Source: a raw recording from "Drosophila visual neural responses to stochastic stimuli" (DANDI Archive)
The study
The authors alter ion channel expression in single cell types of the living fruit fly's motion-detection circuit and ask how the timing of excitatory and inhibitory inputs to the direction-selective T4 and T5 cells relates to speed tuning.

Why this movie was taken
It is one of many recordings of single cell types during visual stimulation, not chosen for what it shows, so it may be uneventful. It shows Mi1 neurons, excitatory medulla inputs to T4, in the optic lobe of a female fly with RNAi against the glutamate-gated chloride channel in Mi1. One grey panel: two-photon fluorescence (930 nm) of GCaMP6f, brighter when calcium rises. What was shown during the clip is not stored; horizontal stripes or uniform flicker are probably stray stimulus light. The clip covers 0 to 59.69 s near the end of the recording, in 195 frames about 0.31 s apart, each averaging 4 raw frames, so faster changes are blurred. Times assume 13 Hz (the series header says 3 Hz, taken as an error). Frames appear already motion-corrected; 65 raw frames shifted by over 8 px were moved back, leaving black margins, and jumps may remain. Smoothed by 1 px, fixed contrast, no bleaching correction; scale not recorded, orientation possibly rotated or mirrored.

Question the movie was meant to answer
Does calcium in these Mi1 neurons change during the visual session, and if so where, when and with what time course?

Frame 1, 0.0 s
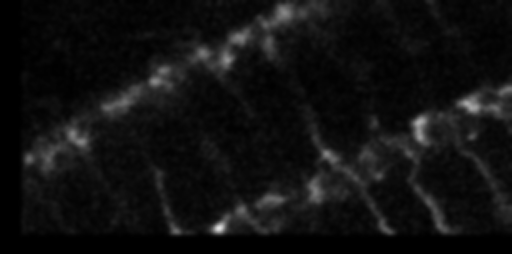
Mi1 neurons repeat about once per visual column, each sending one neurite through the medulla with arbors in layers M1, M5 and M9-10. In other work, their main drive comes from L1, which releases glutamate and is hyperpolarised by light. Brightening therefore relieves chloride-mediated inhibition, and Mi1 depolarises, admits calcium and releases acetylcholine onto T4 dendrites in M10. RNAi against GluClα in Mi1 removes one sign-inverting input, but it need not silence the cell: in an earlier study, Mi1-specific loss or knockdown left ON calcium responses in M1 indistinguishable from controls, because parallel pathways can also carry them (PMC6845231).

Here the arbors form two parallel layers, joined by faint neurites crossing the sparsely labelled zone between them. The beaded layer, beyond which little is labelled apart from one very faint process, is probably the M9-10 output terminals. The other is probably M5, since its neurites continue out of the field, presumably toward M1; layer identity remains an inference.

GCaMP6f reports modest, uneven signal: strongest in a few M5-like arbors and varicosities, moderate in the putative terminals and dim in the connecting neurites. One frame cannot separate resting calcium from differences in indicator content, membrane packing or focal depth, so this is a starting level, not evidence of a response.

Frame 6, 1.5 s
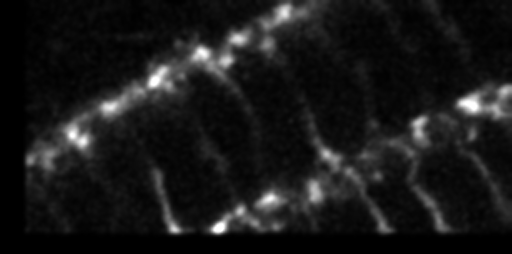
Mi1 calcium probably rises across several neighbouring columns, though tissue movement makes the size of the rise uncertain. Some putative M9-10 terminals brighten modestly by 0.9 s, the signal falls back at 1.2 s, and by 1.5 s most terminals, along with several M5-like arbors, are at their brightest so far. The last step takes one 0.3 s frame, fast enough for GCaMP6f to report calcium entering through voltage-gated channels during depolarisation. A shared rise in both layers would fit drive common to many columns, such as a luminance change reaching them through L1 or other inputs, but the stimulus is unknown.

The caution comes from the connecting neurites: different ones appear and fade between frames, and a different neurite becomes traceable during the 1.2 s dip. The focal plane is therefore probably shifting, which could explain the dip and part of the rise. A sustained or repeating increase in the same terminals would strengthen the calcium reading. Nothing here isolates the effect of GluClα knockdown.

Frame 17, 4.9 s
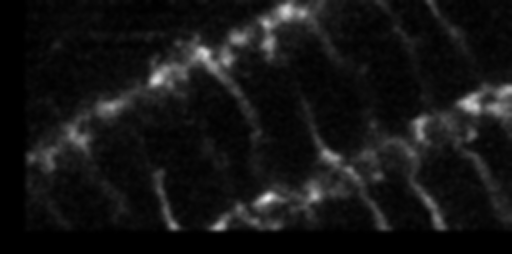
Mi1 calcium stays raised across neighbouring columns for about three seconds, then falls. From 1.5 to 4.3 s the putative M9-10 terminals fluctuate and peak at 4.3 s but never drop back toward their starting level, so this looks like one maintained phase rather than separate rises. By 4.9 s they have lost about 40% of their peak signal, and several M5-like arbors dim with them. A fall within about 0.6 s is compatible with channels closing, calcium being cleared and GCaMP6f unbinding it.

The background light gives a clue to the cause. It varies irregularly from frame to frame until about 4 s, then takes on a regular fine striping from 4.3 s, just as calcium begins to fall. If this is stray stimulus light, a fluctuating screen probably kept driving Mi1 through repeated brightness increases, and a different, steadier pattern withdrew that drive. This is one coincidence so far.

The neurite leaving one terminal stays bright at 4.9 s while nearby terminals fade and other neurites become easier to trace, so a focal shift may account for part of the drop.

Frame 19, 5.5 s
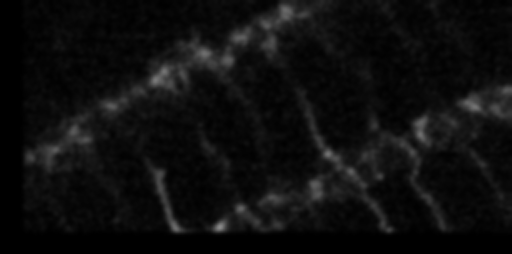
Mi1 calcium probably keeps falling toward baseline across several columns, but a shift in focal depth is clearly mixed in. The putative M9-10 terminals and most M5-like arbors dim in two steps, at 5.2 and 5.5 s, to about a third of their 4.3 s level, while the same varicosities stay recognisable in place. A shared decline lasting about 1.2 s from the peak fits weaker depolarisation, with calcium extruded or buffered and GCaMP6f releasing it. If so, acetylcholine release onto T4 probably falls too, though release is not measured here. The background keeps its fine striping, consistent with a stimulus that no longer drives Mi1 strongly.

The connecting neurites do not follow together. The one leaving a bright terminal at 4.9 s nearly vanishes, one in a neighbouring column can be traced farther toward the terminals, another faint one emerges, and the neurite at the M5 side stays bright. Calcium alone would hardly swap visible neurites this way, so tissue probably moved through the plane.

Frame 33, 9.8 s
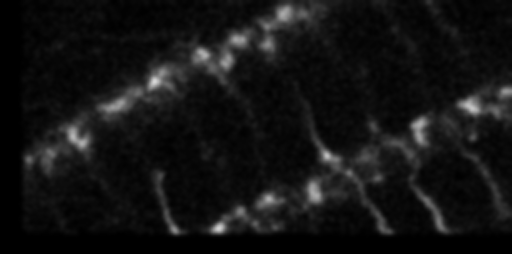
Mi1 calcium now rises sharply across neighbouring columns after a few seconds near a low level. The putative M9-10 terminals and most M5-like arbors fade from 5.5 to about 7.1 s. The terminals stay dim until 9.2 s, then all brighten together about 2.5-fold within 0.6 s, well above their 5.5 s level.

This is the strongest evidence so far for a visual response. The fine striping of the background light, present through the whole low phase, disappears between 8.9 and 9.5 s, just as the rise begins. The unlabelled zone itself brightens far too little for stray light to supply the gain. At 7.7 s similar neurite segments and terminal outlines were visible as at 9.8 s, yet the varicosities were far dimmer, so refocusing alone is unlikely to explain the rise.

A changed, probably fluctuating stimulus may have depolarised Mi1 through shared L1 drive and opened voltage-gated calcium channels in both arbors. Such a response despite the knockdown would agree with earlier work in which Mi1 kept its ON responses when only its own GluClα was reduced (PMC6845231), through residual channel or parallel inputs. Smaller swings among M5-like arbors between 7.1 and 9.2 s track changing neurite visibility and are probably movement.

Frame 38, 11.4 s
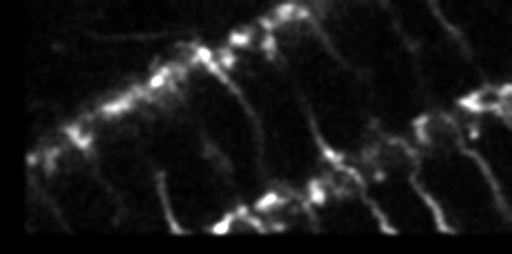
Mi1 calcium gains roughly another quarter by 10.2 s and then stays raised across neighbouring columns, rather than falling straight back. The putative M9-10 terminals hold about that level through 11.1 s, with small frame-to-frame swings. GCaMP6f signals usually decay within several hundred milliseconds, so a plateau lasting over a second implies continued or repeated calcium entry, perhaps from brief inputs merged by averaging. The background light fluctuates irregularly throughout, as it did in the first raised phase, which fits repeated brightness increases. In other work, GABA receptors containing Rdl support the sustained part of the Mi1 light response while GluClα mainly shapes its peak (PMC6845231), so a plateau need not depend on GluClα.

The jump at 11.4 s is weaker evidence for new calcium entry. Terminal cores and several M5-like arbors brighten, but their outlines also sharpen, and one terminal's neurite suddenly becomes bright and continuous while another, clearest at 10.5–10.8 s, fades to a fragment. Tissue probably moved to a different depth and was steadier during this average. A modest calcium rise may be added, but its size cannot be judged here.

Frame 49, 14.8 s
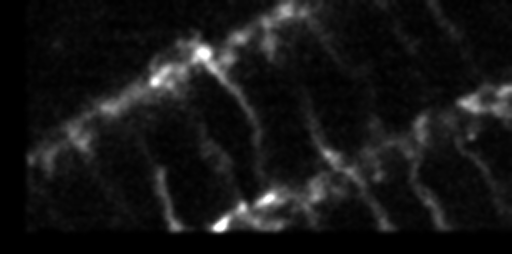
Mi1 calcium stays raised, and probably climbs slightly, until about 14.2 s, then falls across neighbouring columns by 14.8 s. The putative M9-10 terminals remain bright through 12.9 s, dim and blur at 13.5 s, recover at 14.2 s to their brightest of this phase and fade again. Calcium had therefore not declined steadily by then, and the 13.5 s dip may be largely movement.

The fine background striping returns at about 14.5 s as the fall begins, repeating the pairing seen near 4.3 s. The fall fits less calcium entry once the stimulus changes, with clearance and GCaMP6f unbinding. Most terminals weaken strongly while one terminal and its neurite stay clear, so dimming is not uniform. But one M5-like varicosity becomes diffuse, so a depth change still adds to the loss.

At 12.6 and 14.2 s, one neurite can be followed from a terminal into the M5-like layer and, apparently, onward. This supports both layers belonging to the same Mi1 cells.

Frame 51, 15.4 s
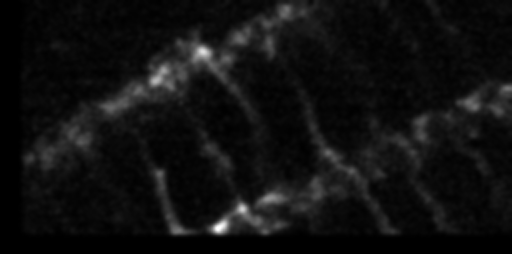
Mi1 calcium probably keeps falling across neighbouring columns, extending the decline that began after 14.2 s. The putative M9-10 terminals dim at 15.1 s and again at 15.4 s, now including the terminal that had stayed clear, and several M5-like arbors weaken with them. At 15.1 s the fine processes around the terminals are as sharp as before or sharper while the varicosities are dimmer, so blur alone does not explain that step. The terminals have lost more than half their signal over about 1.2 s, much like the fall after 4.3 s, which fits reduced calcium entry as depolarisation wanes, with clearance and GCaMP6f unbinding setting the tail.

Depth still changes. The clear terminal's neurite fades along its length, while neurites in two neighbouring columns become easier to follow toward the terminal layer, a swap like the one at 5.5 s. The 15.4 s step, where terminals also soften, is therefore weaker evidence. Any drop in acetylcholine release onto T4 remains inferred.

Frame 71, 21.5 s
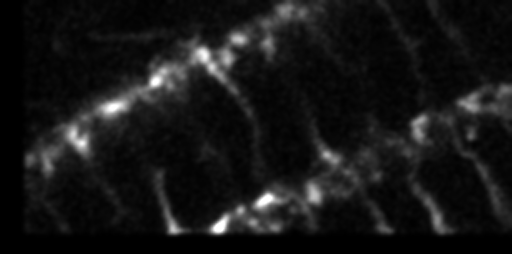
Mi1 calcium falls to a low level across neighbouring columns, stays there for about three seconds, then rises again in both layers. The putative M9-10 terminals have lost much of their signal by 16.3 s and are faintest around 18.5–19.4 s, while a connecting neurite in a middle column stays traceable, so lost focus alone does not explain the quiet phase. The rise begins at 19.7 s, sags slightly at 20.3 s and builds through 20.6 s with similar neurites in view, so renewed calcium entry is likely. Recovery also rules out bleaching as the main cause of the decline.

The larger jump by 21.5 s is mixed: varicosities sharpen, one terminal's neurite reappears, others emerge and the middle one fades, so depth shifted too.

The background light again predicts the change: its fine striping lasts until 18.8 s and gives way to irregular fluctuation by 19.1 s, shortly before calcium rises, and a dark moment at 20.3 s coincides with the sag. Together with the switch near 9.3 s, this makes a stimulus alternating roughly every 5 s between a fluctuating pattern and one that drives Mi1 little the likeliest cause. Both background patterns have a similar average level, so fluctuation rather than mean brightness probably matters.

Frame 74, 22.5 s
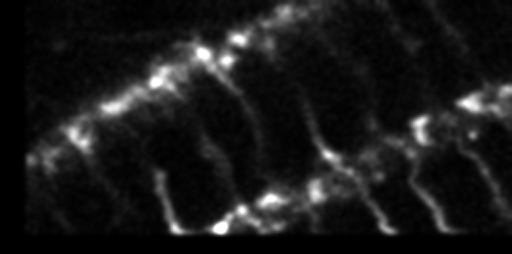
Mi1 calcium probably stays high across neighbouring columns, nearly three seconds into the phase that began near 19.7 s. The putative M9-10 terminals hold much of their signal through 21.8 s, soften slightly at 22.2 s, then brighten at 22.5 s along with several M5-like arbors. A maintained signal fits continuing calcium entry during depolarisation, as after 9.8 s, and the background light is again fluctuating irregularly.

The 22.5 s step may include extra calcium, but it is uneven. Several terminal cores become brighter and more compact, while a varicosity farther along the same layer fades and one M5-like arbor weakens slightly. The neurite of the brightest terminal, continuous at 21.8 s, dims as neurites in two columns nearer the middle strengthen. Depth is therefore shifting again. If one of these is the middle neurite seen during the quiet phase, the plane has moved partly back to that depth, and the much brighter terminals would support a real calcium difference between phases.

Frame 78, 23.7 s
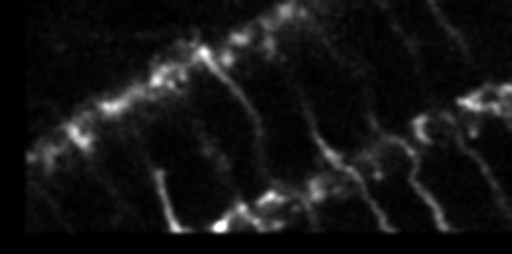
Mi1 calcium fluctuates within its high phase across neighbouring columns, about four seconds after the phase began near 19.7 s. The putative M9-10 terminals dim through 23.1 s, recover at 23.4 s, then slip by 23.7 s, with several M5-like arbors also weaker than at 22.5 s. The 23.1 s dip is partly movement, since terminals blur and a middle-column neurite fades with them.

The 23.7 s state is better evidence for a small calcium decrease: fine processes around the terminals separate into small points, and neurites in several columns are as continuous as at 22.5 s or more so, yet the varicosities are dimmer. Lost focus would hardly do that, although a small depth shift could still move the plane off the varicosity centres. The background light also dips at 23.7 s. Weaker calcium entry during a darker moment of a fluctuating stimulus is therefore possible, but the fall is modest and the signal remains more than twice the quiet level near 19 s, so this step alone does not show the high phase ending.

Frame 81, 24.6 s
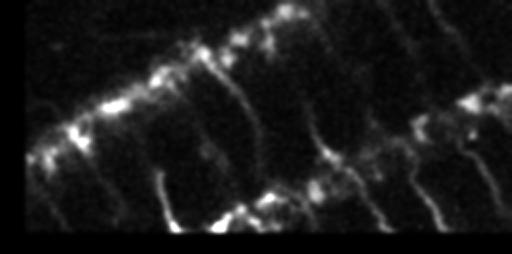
Mi1 calcium probably dips and then rises again across neighbouring columns by 24.6 s, about five seconds after the phase near 19.7 s began. The putative M9-10 terminals first dim at 24.0 s and recover little by 24.3 s; because connecting neurites fade with them, much of that dip is probably movement, although a darker moment of background light just before could also have reduced the drive. Within the next 0.3 s frame the terminals brighten well beyond their 23.7 s level, most strongly in the columns at one end of the layer, along with several M5-like arbors.

The rise comes with a clear change in the light: between 24.0 and 24.6 s the unlabelled background brightens evenly by more than half. That adds less than a tenth of the terminals' gain, so the rest is not stray light, and a brightness increase is just what should depolarise Mi1. Allowing for the background, the thick neurites gain little, which favours calcium entry in the varicosities. Depth still contributes: thin neurites below the brightest terminals become easier to trace, and one curved M5-like arbor hardly gains. The size of the rise is therefore uncertain.

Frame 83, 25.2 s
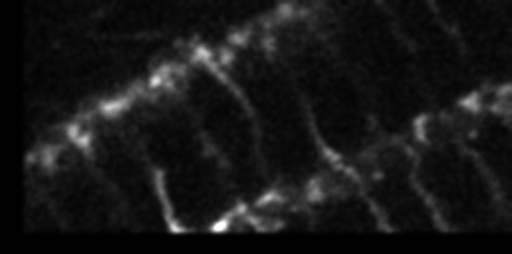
Mi1 calcium probably starts to fall across neighbouring columns right after the 24.6 s peak, in two steps. At 24.9 s the putative M9-10 terminals lose signal while the fine processes around them stay about as distinct, which favours reduced calcium entry, with clearance and GCaMP6f unbinding. At 25.2 s terminals dim further, most strongly in the columns at the end that had just gained most, but they also soften and their thin neurites blur away, so movement adds to this step.

The loss is uneven: the thick neurite nearest those terminals and the middle-column neurite stay clear, and the curved M5-like arbor that barely gained at 24.6 s also loses little. The background light meanwhile stays bright and no longer fluctuates. If it reflects the screen, calcium falling under maintained light would fit a neuron driven by brightness increases rather than by steady brightness.

Shared declines now begin near 4.3–4.9, 14.2–14.8 and 24.6–24.9 s, roughly 10 s apart, each with a change in background light. This strengthens the idea of a slowly alternating stimulus as the source of the rhythm.

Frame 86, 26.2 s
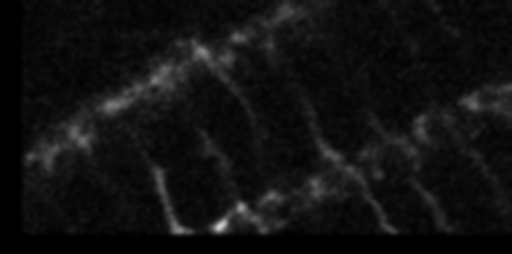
Mi1 calcium probably keeps falling across neighbouring columns, continuing the decline that followed the 24.6 s peak. The putative M9-10 terminals dim slightly at 25.5 s, then more strongly at 25.8 and 26.2 s, and most M5-like arbors weaken with them. At 25.5 s the fine processes around the terminals are sharper although the terminal cores are dimmer, so blur does not explain that step. The fall now spans about 1.5 s without recovery, longer than a brief GCaMP6f transient usually takes to decay, so calcium entry probably tapers as depolarisation wanes rather than stopping at once.

Depth still shifts: by 26.2 s the neurite between the two clearest ones in the terminal-side columns becomes traceable into the M5-like layer, while the one leaving the bright terminal fades. The middle-column neurite and the thick one stay clear, which argues against wholesale loss of focus. The continued decline supports the slow alternation, though a third quiet phase is not yet established.

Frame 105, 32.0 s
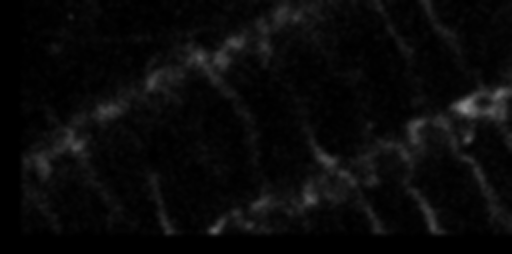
Mi1 calcium reaches a third low phase across neighbouring columns just as the background light drops, but M5-like arbors in the end columns first brighten on their own. Between 26.2 and 26.5 s the background falls by more than half in one frame and loses its earlier flicker and striping, so the stimulus or another light source has probably gone dark. The terminals lose little in that step, because their calcium was already falling.

From 27.1 to 28.9 s the end-column arbors and the bead beside them gain strongly, in two bursts, while the putative M9-10 terminals in view stay below their 26.2 s level. Neurites of the end columns also become traceable at 27.1 and 28.9 s, so depth contributes, though locally raised calcium is possible. The terminals of these columns appear to lie outside the field, so a matching rise there cannot be tested.

By 30.2 s both layers dim, although the middle-column neurite stays traceable, which favours reduced calcium entry. The terminals remain dim to 32.0 s, when the end arbors partly recover as their neurites reappear, probably through refocusing. The earlier rhythm predicted another rise near 29–30 s. With the light changed, its absence fits withdrawal of the visual drive rather than contradicting it.

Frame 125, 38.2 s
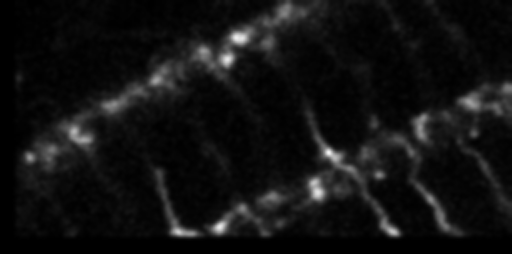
Mi1 calcium probably recovers across neighbouring columns after a long low phase, first gradually and then steeply. The putative M9-10 terminals are faintest at 32.9 s, partly because movement blurs the whole plane, and remain low at 34.2 s. They brighten by 35.1–36.0 s, hold through 37.2 s and reach their highest level of this stretch at 38.2 s with most M5-like arbors. At 36.0 s the same terminal and middle-column neurites are in view as at 32.0 s, yet the terminals are brighter, favouring renewed calcium entry during depolarisation.

The last step is mixed. Varicosity cores become compact and the middle-column neurite brightens strongly, so steadier, better-focused tissue contributes, although calcium may also rise in the neurite. The end-column arbors peak at 35.1 s, dim while the terminals hold, and rise again only by 37.5 s, so they follow the shared rise loosely.

Terminals stayed low for roughly 8 s and then took over 3 s to recover, whereas earlier rises took 0.6 s to about 2 s. The background light stays low and steady, so no visible change in stimulus accompanies this rise; spontaneous activity, a change in the animal's state or a stimulus that leaves no stray light are all possible.

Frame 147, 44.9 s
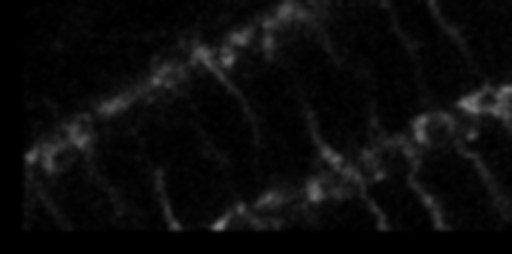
Mi1 calcium stays moderately raised, peaks again near 42.2 s, and then falls first in the terminals and later in the end columns, so neighbouring columns are not always driven together. The putative M9-10 terminals hold near their 38.2 s level to 39.1 s, ease down by 40 s, and then reach a higher peak at 42.2 s. Movement doubles the neurites just before, at 41.8 s, so sharpening adds to that peak, but the signal also exceeds that of earlier sharp frames.

The M5-like arbors of the end columns and the bead beside them peak about 0.6 s later, at 42.8 s, and stay bright to 43.4 s as the terminals and middle M5-like arbors dim. At 39.4 and 43.7 s much the same terminal and end-column neurites are in view, yet the end arbors are nearly a fifth brighter and the terminals about 15% dimmer. These opposite changes are small but favour a local difference in calcium, as in the 27–29 s event. Because Mi1 is columnar, spatially structured input could produce this offset, but that is a guess.

By 44.9 s both groups are low. Arbor outlines remain distinct, consistent with falling calcium, but neurites dim too, so depth probably contributes.

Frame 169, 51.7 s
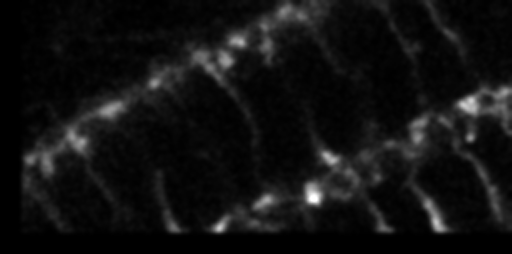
Mi1 calcium stays low from about 45 to 48 s, then recovers across neighbouring columns. The putative M9-10 terminals are dimmest at 47.4–48.0 s, brighten by half within one frame at 48.3 s, slip slightly by 49.5–49.8 s and regain signal by 50.5 s. The best comparison is 46.2 with 50.5 s: the middle-column neurite and the arched process beside it look nearly the same, so depth is similar, yet the terminals and the M5-like varicosity near the middle neurite are clearly brighter. The neurite shaft there barely gains. This favours calcium entry in varicosities during renewed depolarisation. The curved M5-like arbor hardly changes, so not every arbor follows. The background light stays low and shows no change that would mark a stimulus.

The larger step by 51.7 s is mixed. That M5-like varicosity becomes one of the brightest structures and the end-column arbors gain too, but the middle neurite fades above its swelling, the curved arbor changes outline and other neurites sharpen. Depth therefore shifted, and whether the end columns truly joined the shared rise is uncertain.

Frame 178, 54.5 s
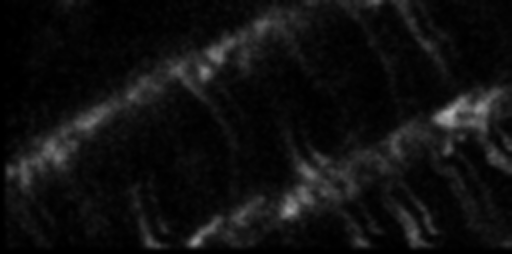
Mi1 calcium probably peaks across the middle columns at 52.0 s and then declines, while the end-column arbors peak about 0.6 s later and fall less far. The putative M9-10 terminals and several M5-like arbors gain about a third within one frame by 52.0 s, then dim through 53.2 s. The end arbors surge at 52.3–52.6 s, the same order and delay as near 42–43 s. At 51.7 and 54.2 s the same curved terminal neurite and arbor outlines are in view, so depth is similar. Yet by 54.2 s the terminals and the M5-like varicosity near the middle neurite are dimmer, favouring reduced calcium entry, while the end-column arbors remain at least as bright as at 51.7 s. Columns therefore seem partly out of step, perhaps because their inputs differ.

The surges at 52.0 and 52.6 s are mixed, because the middle neurite becomes continuous through the M5-like layer as the terminal neurite fades. The end arbors' dimming by 52.9 s, with those neurites still in view, is better evidence of falling calcium.

At 54.5 s neurites appear doubled because tissue moved during averaging, so the abrupt loss of signal says little about calcium.

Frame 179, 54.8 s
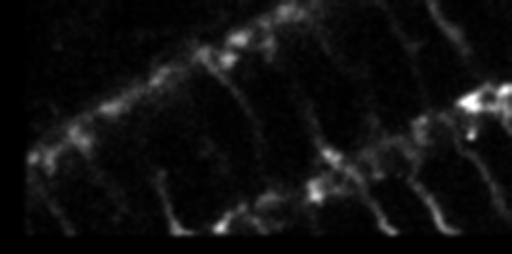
Mi1 calcium probably did not collapse at 54.5 s. Most of the signal returns within one 0.3 s frame, as the doubled neurites resolve into single, continuous processes and the varicosities become compact again. The whole array of columns has also been displaced sideways, so the brain clearly moved, and much of this recovery is blurred signal being gathered back into narrow structures rather than new calcium entry.

The end-column M5-like arbors and the bead beside them gain most and are by far the brightest structures, while the arched and curved arbors in the adjacent columns stay dim and the putative M9-10 terminals reach only a moderate level. Sharpening alone might not produce so uneven a gain, so calcium probably remains higher in the end columns, consistent with columns being partly out of step. Depth or indicator content could also contribute, and a fresh rise cannot be established from this step.

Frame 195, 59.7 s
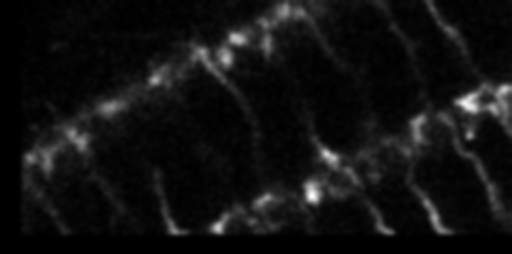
Mi1 calcium in the middle columns stays near a moderate level with small fluctuations, while the end columns fall from a late peak. The end-column M5-like arbors and their bead are brightest at 55.1 s and lose about half their signal by 56.6 s while neighbouring neurites remain traceable, favouring reduced calcium entry. The putative M9-10 terminals hardly change from 55.1 to 59.4 s; softening at 57.2 s is mostly movement, and the changing neurites at 58.8 s show a depth shift.

The terminals gain clearly only in the last frame. At 56.3 and 59.7 s much the same terminal neurites are in view, yet terminals and the M5-like varicosity near the middle neurite are brighter at 59.7 s. Calcium entry is possible, but neurites brighten too, and one frame cannot confirm it. The end arbors recover partly, staying below their 54.8 s level.

Over the minute, Mi1 calcium followed a roughly 10 s rhythm through the first 26 s, rising as the background light began to fluctuate and falling as it turned to fine striping or stopped changing. After that light dropped at 26.5 s, smaller and less synchronous changes continued without a fixed rhythm. Visual drive is therefore likely in the first part, but no GluClα knockdown effect can be established from these cells.

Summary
Mi1 neurons carry brightness-related signals through each medulla column to T4. In other work, light reduces glutamate release from L1, relieving chloride-mediated inhibition, so Mi1 depolarises, calcium enters and acetylcholine is released; Mi1-specific GluClα loss left ON responses intact, through parallel inputs (PMC6845231). Here GCaMP6f labels two arbor layers, probably M9-10 terminals and M5, joined by thin neurites.

For the first 26 s, Mi1 calcium alternated about every 5 s between high and low levels, together across columns. It was high at 1.5–4.3 s, 9.8–14.2 s and from 19.7 s to 24.6 s, and low at about 6–9 and 16–19 s. Rises followed the moment the faint background light, probably stray stimulus light, began to fluctuate irregularly; the first two falls began as it returned to a regular fine striping, and the third followed a bright, unchanging background. At 26.5 s this light dropped abruptly. Calcium then stayed low to about 34 s and varied more slowly, with terminal peaks near 39, 42.2 and 52.0 s and a low at 45–48 s. End-column arbors were then often out of step. Brain movement repeatedly changed which neurites were in focus, so amplitudes are uncertain.

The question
Largely answered: calcium changes in both layers, and in the first 26 s visual drive is the likeliest cause. Most putative terminals and M5-like varicosities were about three- to fourfold brighter in high than in low phases; curved and end-column arbors about twofold. Rises took 0.6 s at 9.2–9.8 s and about 2 s after 19.7 s; falls took 1–2 s, with half the change gone about 0.6 s after the peak. Within high phases, frame-to-frame calcium changes tended to follow those in the background light by about one frame. Other recordings, two with the same RNAi and one from a control fly, alternate with the same 10 s period, so the rhythm is not peculiar to this fly or genotype. These times depend on the assumed 13 Hz rate. The jumps at 11.4, 38.2 and 54.5–54.8 s include strong focus or movement effects. The exact stimulus is not stored, and nothing here isolates a GluClα effect.

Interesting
1. Columns became less synchronous once the background light dropped. End-column arbors and terminals rose and fell closely together before 26 s but only loosely afterwards, and the end arbors peaked about 0.6 s later near 42–43 and 52 s. Shared visual drive may synchronise columns, leaving local or spontaneous inputs when it stops, or depth may shift locally. Moderate-to-low confidence; map receptive fields, record in darkness and image volumes with a calcium-insensitive red marker.

2. Calcium changed with fluctuation of the background light rather than clearly with its average level, which was similar in high and low phases, and it fell under bright, unchanging light after 24.6 s. This fits a neuron that responds to brightness increases and adapts to steady light. Moderate confidence, because out-of-focus fluorescence also enters the background; record the screen with a photodiode and vary mean and contrast separately.

3. A thin process lies beyond the putative terminal layer, faint at first, clearest at 11.4 s and faint again at 59.7 s. Its signal rises and falls with the terminals, so it probably contains GCaMP6f rather than being autofluorescent; it could be a stray Mi1 branch or another labelled cell, and it makes the layer assignment less secure. Its presence is fairly certain, its identity is not; use single-cell labelling with neuropil counterstaining.

